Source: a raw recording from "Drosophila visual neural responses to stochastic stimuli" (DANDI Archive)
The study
The authors image neurons of the motion-detection circuit in the optic lobe of living Drosophila viewing visual stimuli. They alter ion channel expression in single cell types to ask how the timing of excitatory and inhibitory inputs to the direction-selective T4 and T5 cells relates to the speed tuning of motion detection.

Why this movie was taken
It is one of many recordings, here from a female control fly with no manipulation listed (Tm3_GC6f); other flies in the set have channel manipulations in Tm3 or Mi1. Tm3 neurons, excitatory medulla inputs to T4, carry GCaMP6f, which brightens as calcium rises. Two-photon imaging, 930 nm excitation; one greyscale fluorescence panel. The clip covers 0 to 59.69 s in 195 frames, each averaging 4 raw frames (about 0.31 s per frame, from the stated 13 Hz; a conflicting 3 Hz header is taken to be an error), from the middle of a longer recording. Fixed contrast, gamma 0.9, 1 px smoothing, enlarged 2x. Scale, orientation and the stimulus during this clip are not recorded. Stored frames appear already motion-corrected, which can leave black margins and jumps; bleaching is not corrected. Horizontal stripes or uniform flicker are probably stray stimulus light. The clip was not chosen for its content and may be uneventful.

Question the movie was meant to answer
Does the fluorescence of Tm3 neurons in a control fly change over time during a visual stimulus session, and if so where and how fast?

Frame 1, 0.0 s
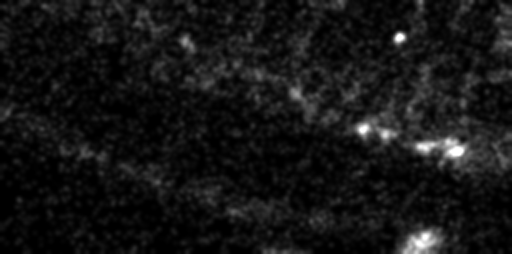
Tm3 is a columnar neuron that repeats across the medulla, the second visual neuropil of the fly. Other work shows that each cell gathers input in the outer medulla, much of it from L1, and sends an axon inward to layers 9 and 10, where it excites T4 dendrites, and on to the lobula. L1 releases glutamate, which inhibits Tm3, so a brightness increase silences L1 and lets Tm3 depolarize. Calcium then enters through voltage-gated channels, and GCaMP6f brightens. T4 compares such fast excitation with delayed and inhibitory inputs, so Tm3 kinetics matter for speed tuning; this control fly shows them with its channels unaltered.

Here Tm3 processes form two faint, roughly parallel bands, probably arbor or terminal layers of the medulla, with weak strands above the upper band that may be neurites running along columns. A few compact varicosities at one end of the upper band stand far above their neighbours, as does a larger mass at the edge of the field. These may hold high calcium, but dense expression or packed membrane would look the same in one frame. The isolated round spot could be a neurite in cross-section or non-neuronal fluorescence. Most of the array is dim, consistent with low resting calcium, though the stimulus state is unknown.

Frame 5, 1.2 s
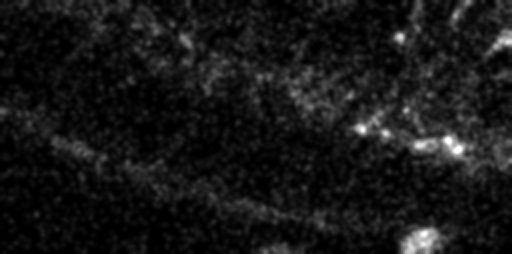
The Tm3 array may begin a shared calcium rise at the end of this interval. Both faint bands hold near their starting level through 0.9 s; at 1.2 s the lower stands roughly a quarter and the upper about a tenth higher, and the oblique neurite at the outer edge of the field brightens with them. One frame only just clears photon noise, so the rise is still provisional. The bright varicosities in the upper band keep their places and most of their brightness for 1.2 s. A single brief GCaMP6f transient would usually have faded noticeably by then, so sustained calcium or dense indicator is more likely, though these frames cannot separate the two.

The isolated round spot instead loses about a quarter of its brightness over about 0.9 s and then levels off. If it is a Tm3 neurite, calcium may be falling as pumps and exchangers clear it; slight tissue movement in depth would dim it too.

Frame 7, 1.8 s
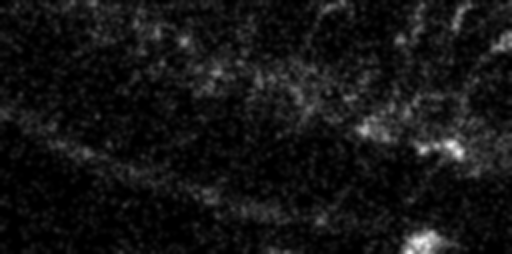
Tm3 brightens across both layers: averaged over 1.5 and 1.8 s, each faint band stands about a tenth above its starting level. Two layers brightening together fit a small calcium rise shared along the array, probably from visual input, although the stimulus is not recorded. The bright structures go the other way. By 1.8 s the round spot has lost about half its brightness within one frame, and both varicosity groups dim with it. They are separate structures, so this is not photon noise; calcium could be falling in them, but a small shift in depth would also dim compact objects more than it dims broad layers.

The thin neurites look broken or continuous from frame to frame, but so little light comes from them that photon noise alone can do this. Their changing outlines therefore do not by themselves show that the tissue moved.

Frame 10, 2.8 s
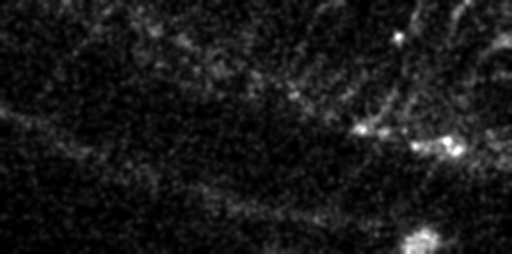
Tm3 holds its shared rise: from 2.2 to 2.8 s the lower band averages about 14% and the upper about 11% above their resting level. A rise in both layers that lasts over a second is better explained by continuing calcium entry across the array than by one brief transient. Meanwhile the round spot and the varicosities recover. The spot, faint at 1.8 s, brightens by 2.2 s, approaches its earlier level by 2.5 s and holds it, and both varicosity groups regain compact peaks. Because these structures dip and return while the bands stay up, they are not simply following the same calcium signal; tissue settling back in depth is a likely cause.

Taking the frames from 1.5 to 2.8 s together, a thin neurite runs past the round spot and down to the innermost varicosity. This is probably a Tm3 process running along a column, with varicosities where it meets the layer. The spot lies beside this neurite rather than visibly on it.

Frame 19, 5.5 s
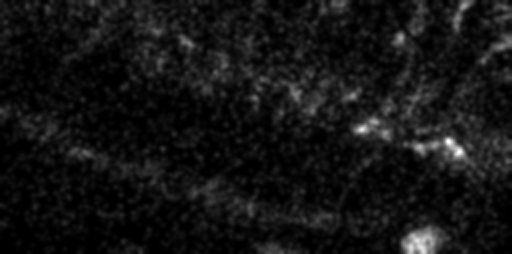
Tm3 stays above rest through most of this interval, the lower band by about 13% and the upper by about 5%. At 4.9 s both layers jump together, the lower by about a third and the upper by about a quarter over rest, and by 5.2 s they have nearly returned. A shared burst of calcium could do this, but the whole field flickers here, probably from stray stimulus light, and the bright structures jump too, so movement may add to it. That flicker suggests the fly is being shown a changing stimulus.

The round spot and the varicosities are bright at 3.1 s, weak from 3.7 to 4.6 s, and regain their earlier pattern within one frame at 4.9 s, then dim by 5.5 s. This recovery is several structures changing at once, so it is real. Shared calcium and a brief return in depth both remain possible.

A thin neurite passes beside the spot toward the inner varicosities, and strands cross the dark gap below both groups when these frames are averaged, consistent with column-running axons.

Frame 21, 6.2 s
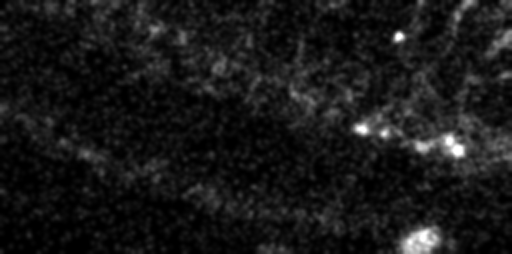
Tm3's shared rise is ending: both faint bands have dropped to about 5% above rest, from more than 10% at 2 to 3 s. Calcium that had stayed up for about 4 s is probably being cleared as the drive to the array weakens. The bright structures again move the other way. The round spot and both varicosity groups are dim at 5.8 s and sharp and bright at 6.2 s, and the large edge mass is brighter in that frame as well. If all of these simply reported the same calcium as the bands, they should have fallen together. Movement in depth, or a signal of opposite sign in the brightest processes, fits better, and this movie cannot separate them.

The fine neurites beside the inner varicosities seem to change between the two frames, but at this light level photon noise could produce that.

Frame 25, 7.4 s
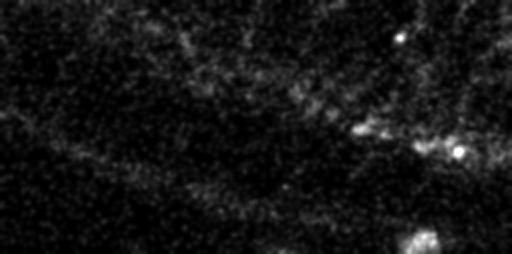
The Tm3 array is back at rest: from 6.5 to 7.4 s both faint bands lie within about 3% of their resting level. The small shared rise that began near 1 s therefore lasted roughly 5 s and ended in both layers together, as expected of calcium following a common input rather than a lasting change in the tissue.

The bright structures stay strong as the bands fall. The round spot weakens a little by 7.1 s and is compact again at 7.4 s, when one of the outermost pair looks weaker beside a bright partner. Differences this small between neighbouring swellings in single frames are hardly above photon noise, so they do not show independent calcium signals.

A thin bridge joins the outer varicosities, which are therefore probably swellings along one neurite, where Tm3 could make or receive synapses. Averaging 5.8 to 7.4 s, the column neurite beside the round spot leads to the inner varicosities, while the spot itself stays isolated.

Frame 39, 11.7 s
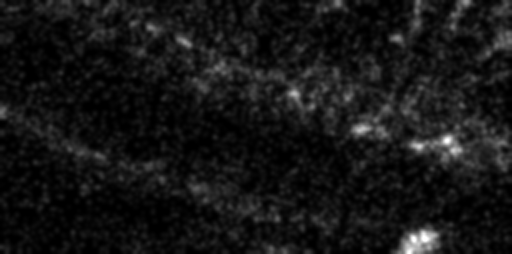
Tm3 stays at rest for most of this interval: both faint bands remain within a few per cent of baseline from 7.7 to about 11 s, and the background flicker is small, so the fly was probably between stimuli. From 11.4 s both bands start to climb together again, the first sign of a second shared rise.

The round spot and the varicosities are near their brightest during the quiet stretch. Sustained brightness with the array at rest suggests dense indicator or steady high calcium rather than one brief transient. As the second rise starts they drop sharply at 11.4 s, and by 11.7 s the spot is faint and the outermost varicosity has dimmed below its close neighbour. Dimming just as the layers brighten could be calcium falling in these processes, but the fly moving as a stimulus begins would also explain it.

The bridge between the outer varicosities persists, supporting swellings on one neurite. Below both groups, averaged frames show thin strands crossing the dark gap, as expected of Tm3 axons linking two arbor layers.

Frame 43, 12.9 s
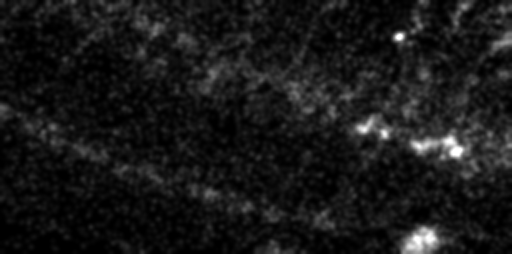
Tm3 is in a second shared calcium rise: from 12.0 to 12.9 s the lower band averages about 17% and the upper about 10% above rest, along their whole length. Background flicker returns at the same time, probably stray light from the display, so the rise is best read as Tm3 responding to a new bout of stimulation. Subtracting that background leaves the rise in place.

The round spot and the varicosities, which dimmed as the rise began, recover during it. The spot stays moderate through 12.6 s and is bright by 12.9 s, when the outermost varicosity again outshines its neighbour and the bridge between them fills in. Added calcium could contribute, but their earlier fall against the bands favours tissue moving and settling.

A thin strand crosses the dark gap from below the inner varicosities toward the lower band, and another neurite reaches the upper band from the outer edge. These are probably Tm3 axon segments linking arbor layers along columns.

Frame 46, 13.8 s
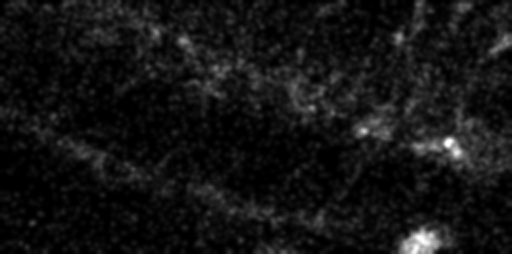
Tm3 keeps its second shared rise: both faint bands stay up from 13.2 to 13.8 s, the lower by about 16% and the upper by about 10%. Over the same frames the bright structures fall. The round spot dims by 13.2 s, holds through 13.5 s, then drops to a smear by 13.8 s, when the inner varicosities blur, the bridge weakens and the outermost varicosity falls below its neighbour. Bands that stay bright while the varicosities drop within 0.3 s cannot share one simple calcium signal. The tissue probably shifted, as it seems to have done at 11.7 s when the outer group had a similar ranking, though a true fall of calcium in these processes is possible.

A thin strand is visible again between the inner varicosities and the lower band, strengthening the case for a Tm3 axon linking two arbor layers. Its brightness stays about constant; photon noise decides whether one frame shows it as continuous.

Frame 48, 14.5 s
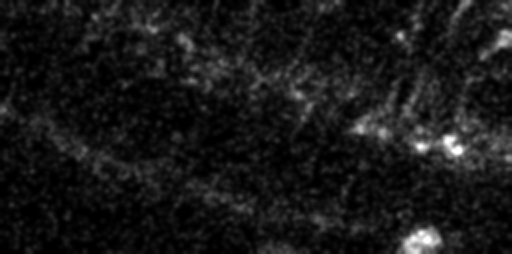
Tm3's second shared rise continues, with the lower band about 12% and the upper about 8% above rest at 14.2 to 14.5 s. The bright structures recover from their fade of 13.8 s. By 14.5 s the outermost varicosity has caught up with its neighbour, the inner end of the bridge is a bright point and the inner varicosities separate again, while the round spot stays weak. Calcium entry could add to this recovery, particularly at the bridge point, but the bands did not dip with the varicosities, so movement remains the likelier cause.

Neurites rising from the upper band near the inner varicosities run nearly parallel. Such repeated processes fit neighbouring Tm3 cells running along columns. The strand crossing the dark gap is no dimmer than before, although it is hard to follow in either frame alone, so it is probably still in the imaging plane.

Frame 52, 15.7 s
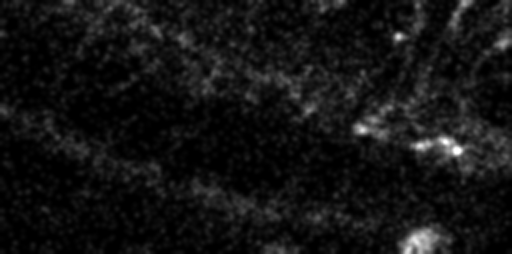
Tm3 remains in its second shared rise through 15.7 s, with the lower band about 17% and the upper about 11% above rest. Calcium has now been up in both layers for about 4 s, much as in the first rise. The large edge mass dims only slightly.

The point at the inner end of the bridge, which brightened at 14.5 s, weakens by 14.8 s, is nearly lost at 15.1 s and returns at 15.4 s. The round spot does not follow it. Swings of this size in one small point are not far above photon noise, so they are weak evidence for either fast calcium changes or separate movement of each process.

At 15.7 s the bridge is a continuous arc with the outer varicosities, supporting swellings along one neurite. The bright outer-edge neurite continues as a faint strand toward the upper band, fitting a column-running Tm3 process.

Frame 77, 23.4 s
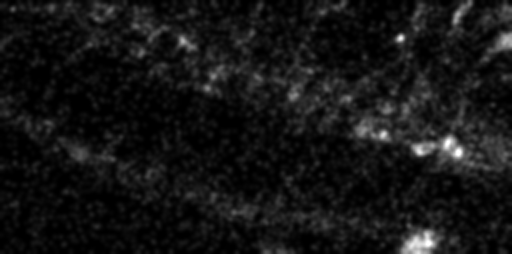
Tm3 falls back to rest and then begins a third shared rise. Both faint bands drop near 16.0 s, stay within about 1% of rest on average until about 21 s, and climb together from about 21.8 s, reaching nearly a tenth above rest by 23.4 s. The rises began near 1, 11.4 and 21.8 s, so the array is following a cycle of about 10 s. Background flicker rises and falls with it, which points to stimulus bouts of about 5 s separated by pauses.

The varicosities tend to run against the bands. The bridge's inner point becomes a third bright swelling by 18.2 s and stays strong through 20.9 s, during the pause, then weakens as the rise starts. Lower calcium during each bout, or movement as the fly responds to it, could do this.

Averaged over these 7 s, the neurite beside the round spot joins the inner varicosities and a strand continues from them across the dark gap to the lower band. The outer-edge neurite likewise reaches the outer varicosities. They probably belong to Tm3 cells in neighbouring columns.

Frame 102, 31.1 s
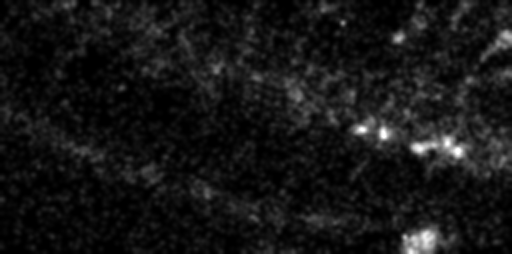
Tm3 completes its third shared rise and pause. Both faint bands climb to a peak near 25 to 26 s, the lower by about 15% and the upper by about 12%, fall together near 26.8 s, rest until about 30 s, and start up again at about 31.1 s. The return on the same 10 s cycle strengthens the case for repeated calcium responses to a timed stimulus.

The varicosities are dim near 24 s, moderate at 27.1 s, and brightest from 28.6 to 31.1 s, mostly during the pause, so they again run roughly opposite to the layers. The large edge mass is a little brighter during the rise. Varicosities that persist this long probably hold dense indicator or sustained calcium, with movement or a calcium drop dimming them during each bout.

Averaged over the interval, the outer-edge neurite runs down to the outer varicosities, and a strand leaves that group toward the lower band. The varicosities therefore probably lie on that column-running Tm3 process, although an overlap at the crossing cannot be excluded.

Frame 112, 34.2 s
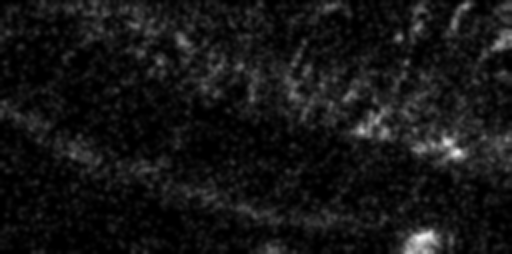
Tm3 is in its fourth shared rise, which began near 31 s: from 31.4 to 34.2 s the lower band averages about 11% and the upper about 8% above rest. The response is modest but arrives on the same 10 s cycle as the earlier three, so calcium entry driven by a repeated stimulus remains the best reading.

The varicosities again weaken during the bout. They dim at 31.7 s, partly recover at 32.0 s, then fall further: by 34.2 s the inner pair is diffuse and the bridge faint. Their decline while the layers stay bright could be calcium falling in these processes, but repeated movement at each bout would also explain it.

A straight strand spans almost the whole dark gap from beside the inner varicosities to the lower band, consistent with a Tm3 axon linking two arbor layers. Several roughly parallel neurites rise from the upper band, as expected of neighbouring columns. One passes beside the round spot on its way to the inner varicosities, so the spot need not belong to that cell.

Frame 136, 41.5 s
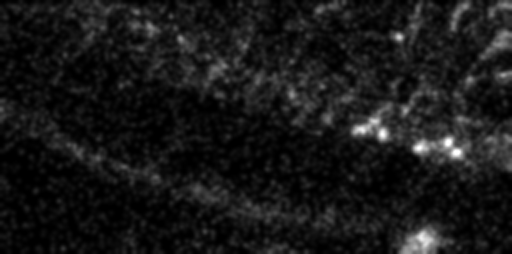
Tm3 ends its fourth shared rise near 35.1 s, rests until about 40.3 s, and begins a fifth near 40.9 s. By 41.5 s the lower band is about a fifth and the upper more than a tenth above rest, so this rise is one of the steepest so far. Calcium therefore seems to rise across the array within about a second of each bout's start.

The varicosities weaken by 36.6 s and recover over about 5 s; by 41.5 s both groups are crisp. Here they are dim during part of the pause and bright as the new rise begins, so their link to the cycle is loose, and movement of the tissue explains that better than a signal strictly opposite to the layers. The large edge mass is dimmer than in the preceding rise.

Averaged over these 7 s, the outer-edge neurite curves through a swelling down to the outer varicosities, and the neurite beside the round spot reaches the inner ones. Each group probably belongs to a different column-running Tm3 process, leaving the round spot as a separate structure.

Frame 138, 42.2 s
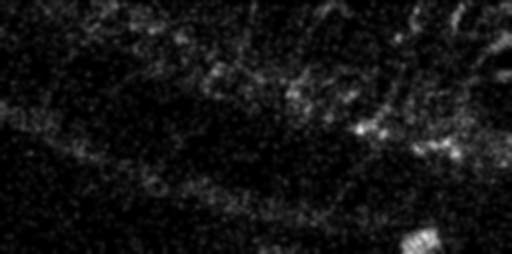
Tm3 stays in its fifth shared rise: at 41.8 and 42.2 s the lower band averages about 14% and the upper about 12% above rest. The bright structures drop at the same time. The varicosities lose their crisp peaks by 41.8 s and the round spot dims over both steps, while the large edge mass holds its level. Layers that stay up while the varicosities fall repeat the pattern of earlier bouts; calcium may drop in these processes, or the fly may move as it responds.

By 42.2 s the outer group looks like a chain of four points. With signals this weak, photon noise can divide one bridge into points, so the count of swellings is uncertain.

A strand climbs from the inner varicosities toward the neurite beside the spot, and another slants from below them across the dark gap to the lower band. Their similar courses suggest one Tm3 cell with varicosities where it passes the upper layer.

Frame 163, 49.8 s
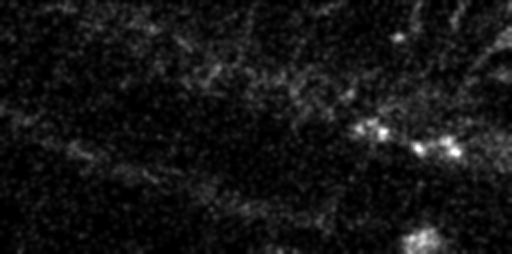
Tm3 carries its fifth shared rise to about 46.5 s and then returns to rest. Through 46 s the lower band stays roughly 15% and the upper roughly 10% above rest; by 47.5 to 49.8 s both are within a few per cent of baseline. The rise lasted about 5.5 s, close to its predecessors.

The varicosities and the round spot weaken during this rise and are at their dimmest at 46.2 s, then brighten sharply by 46.8 s, just as the layers fall. By 47.4 s the outer swellings are bright again, and by 49.8 s the inner group is crisp too. Calcium returning to these processes would explain the recovery, but a change in depth as the bout ends is as likely. The large edge mass is dimmer than earlier in the movie, which could be slow drift or bleaching.

The outer-edge neurite still curves down toward the outer varicosities, with a swelling on its path, and strands from both groups cross the dark gap in averaged frames. This fits two Tm3 processes in neighbouring columns.

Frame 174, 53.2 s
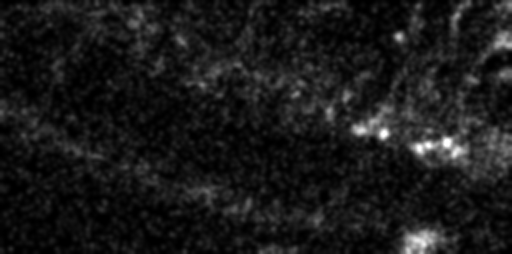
Tm3 rests through 51 s and then begins a sixth shared rise. Both faint bands climb together near 52.0 s, to roughly a tenth above rest by 53 s, again on the 10 s cycle, and the background flicker returns with them. Tm3 calcium is probably rising at the start of another stimulus bout.

The varicosities dip as it starts: they soften from 51.1 s, are diffuse by 52.0 s, when the round spot is almost lost, and are compact again by 52.6 s. A dip this brief at the onset, with recovery while the layers stay bright, fits movement better than a calcium fall lasting the whole bout. The outermost swelling leads its neighbour at 50.5 s and trails it at 53.2 s, but the difference is close to photon noise.

The outer group resolves into four points at 53.2 s, one of them beside the bridge's inner swelling, perhaps a small varicosity. The outer-edge neurite continues past its swelling to this group, and a strand climbs from the inner varicosities, supporting two neighbouring column-running processes.

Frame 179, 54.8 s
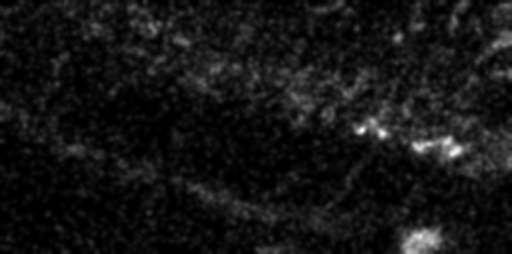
Tm3 holds its sixth shared rise: from 53.5 to 54.8 s the lower band averages about 9% and the upper about 7% above rest, somewhat weaker than in the preceding bout. The outer-edge neurite and the large edge mass are also brighter than they were before the bout.

The round spot and the varicosities stay fairly bright this time, with a peak at 54.2 s, so they do not oppose the layers as they did in most earlier rises. A rise in the bands with bright varicosities argues that the band signal is not merely a by-product of whatever dims those structures. The leading outer swelling changes between frames by little more than photon noise.

At 54.5 s two processes from the outer edge converge on the swelling on the way to the outer varicosities, so it may be a branch point, or two neurites overlapping. Below the inner varicosities a strand crosses most of the dark gap to the lower band, again fitting a Tm3 axon between arbor layers.

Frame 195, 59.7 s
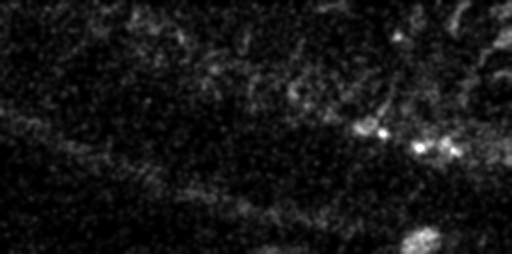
Tm3 returns to rest as the sixth shared rise ends near 55.1 s: both faint bands stay within about 3% of baseline until 59.1 s, and begin to climb again at 59.7 s, when the next bout would be due. Over the minute both layers thus rose and fell six times, by roughly 10 to 15% in the lower band and 7 to 11% in the upper, a weak but repeated calcium response.

The varicosities make one more dip, diffuse at 55.7 and 56.3 s and largely compact by 57.2 s, this time while the layers are falling. Their changes are therefore only loosely tied to the bouts and are more likely movement than a calcium signal. The bridge's inner swelling is often the brightest of the outer group near the end, as the outermost swelling has faded slowly over the minute.

Strands cross the dark gap below the inner varicosities and climb from them, consistent with one column-running Tm3 cell, and the outer-edge neurite runs to the outer varicosities. The 0.3 s frames and weak signal allow only a coarse estimate of response speed.

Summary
Tm3 neurons repeat across the medulla's columns. In other work, a brightness increase silences L1, relieves inhibition and depolarizes Tm3, whose calcium rises to light increments (PMC6845231); Tm3 is probably cholinergic and excites T4 (PMC5435463). GCaMP6f reports that calcium here.

From 0 to 59.7 s, both faint bands, probably arbor or terminal layers, rose and fell together six times on a cycle of about 10 s. Rises began near 1, 11.4, 21.8, 31.1, 40.9 and 52.0 s and ended 4 to 5.5 s later. The changes are too small to see easily in single frames. Background flicker, probably stray stimulus light, increased in about the same periods, so this is probably a calcium response to repeated bouts of stimulation. Two groups of varicosities and a round spot stayed far brighter than the layers, probably from dense indicator or sustained calcium. They dimmed during most bouts and recovered in most pauses, but not in every cycle, so movement is a likely cause. Averaged frames show neurites running along columns to both varicosity groups, and strands continuing across the dark gap to the lower band. These fine neurites stay in view throughout; their flicker in single frames is no larger than photon noise.

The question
Yes, Tm3 fluorescence changes over time, weakly. The lower band rises by about 12% on average (9 to 16% per bout) and the upper by about 9% (7 to 11%), along most of their length, within about a second of onset, and both return to rest within about a second or two after each bout. The rise remains after subtracting background, and allowing for varicosity brightness does not reduce it. Another control fly in this set shows a similar cycle of about 10 s far more strongly, its lower layer brightening about threefold, so the response here is small for a control. Movement could still contribute, the stimulus is not recorded, and with 0.3 s frames a finer response speed cannot be measured.

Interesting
1. A few varicosities stay much brighter than the rest of the upper band, even in pauses. Another control fly also keeps bright points along the lower margin of this layer at rest, so high resting calcium or dense indicator there may be normal. A co-expressed calcium-insensitive red marker would separate these and also correct for movement.

2. The bridge's inner swelling and one of the inner varicosities dim by roughly 15 to 25% in each of the first five bouts while the layers brighten. Calcium might truly fall in these processes, but adjacent outer swellings change in opposite directions, and the sixth bout breaks the pattern for the inner varicosity, so movement at each bout is likelier. Fast volumetric imaging with logged stimuli would test it.

3. The edge mass changes little with the bouts and dims by about 15% over the minute. Averaged frames show a smooth body with no darker interior, so they do not support a cell body with an empty nucleus. Similar oval bodies lie beyond the lower band in another control fly, so it may be a regular feature, such as a cell body or clustered terminals. A z-stack with a nuclear marker would decide.

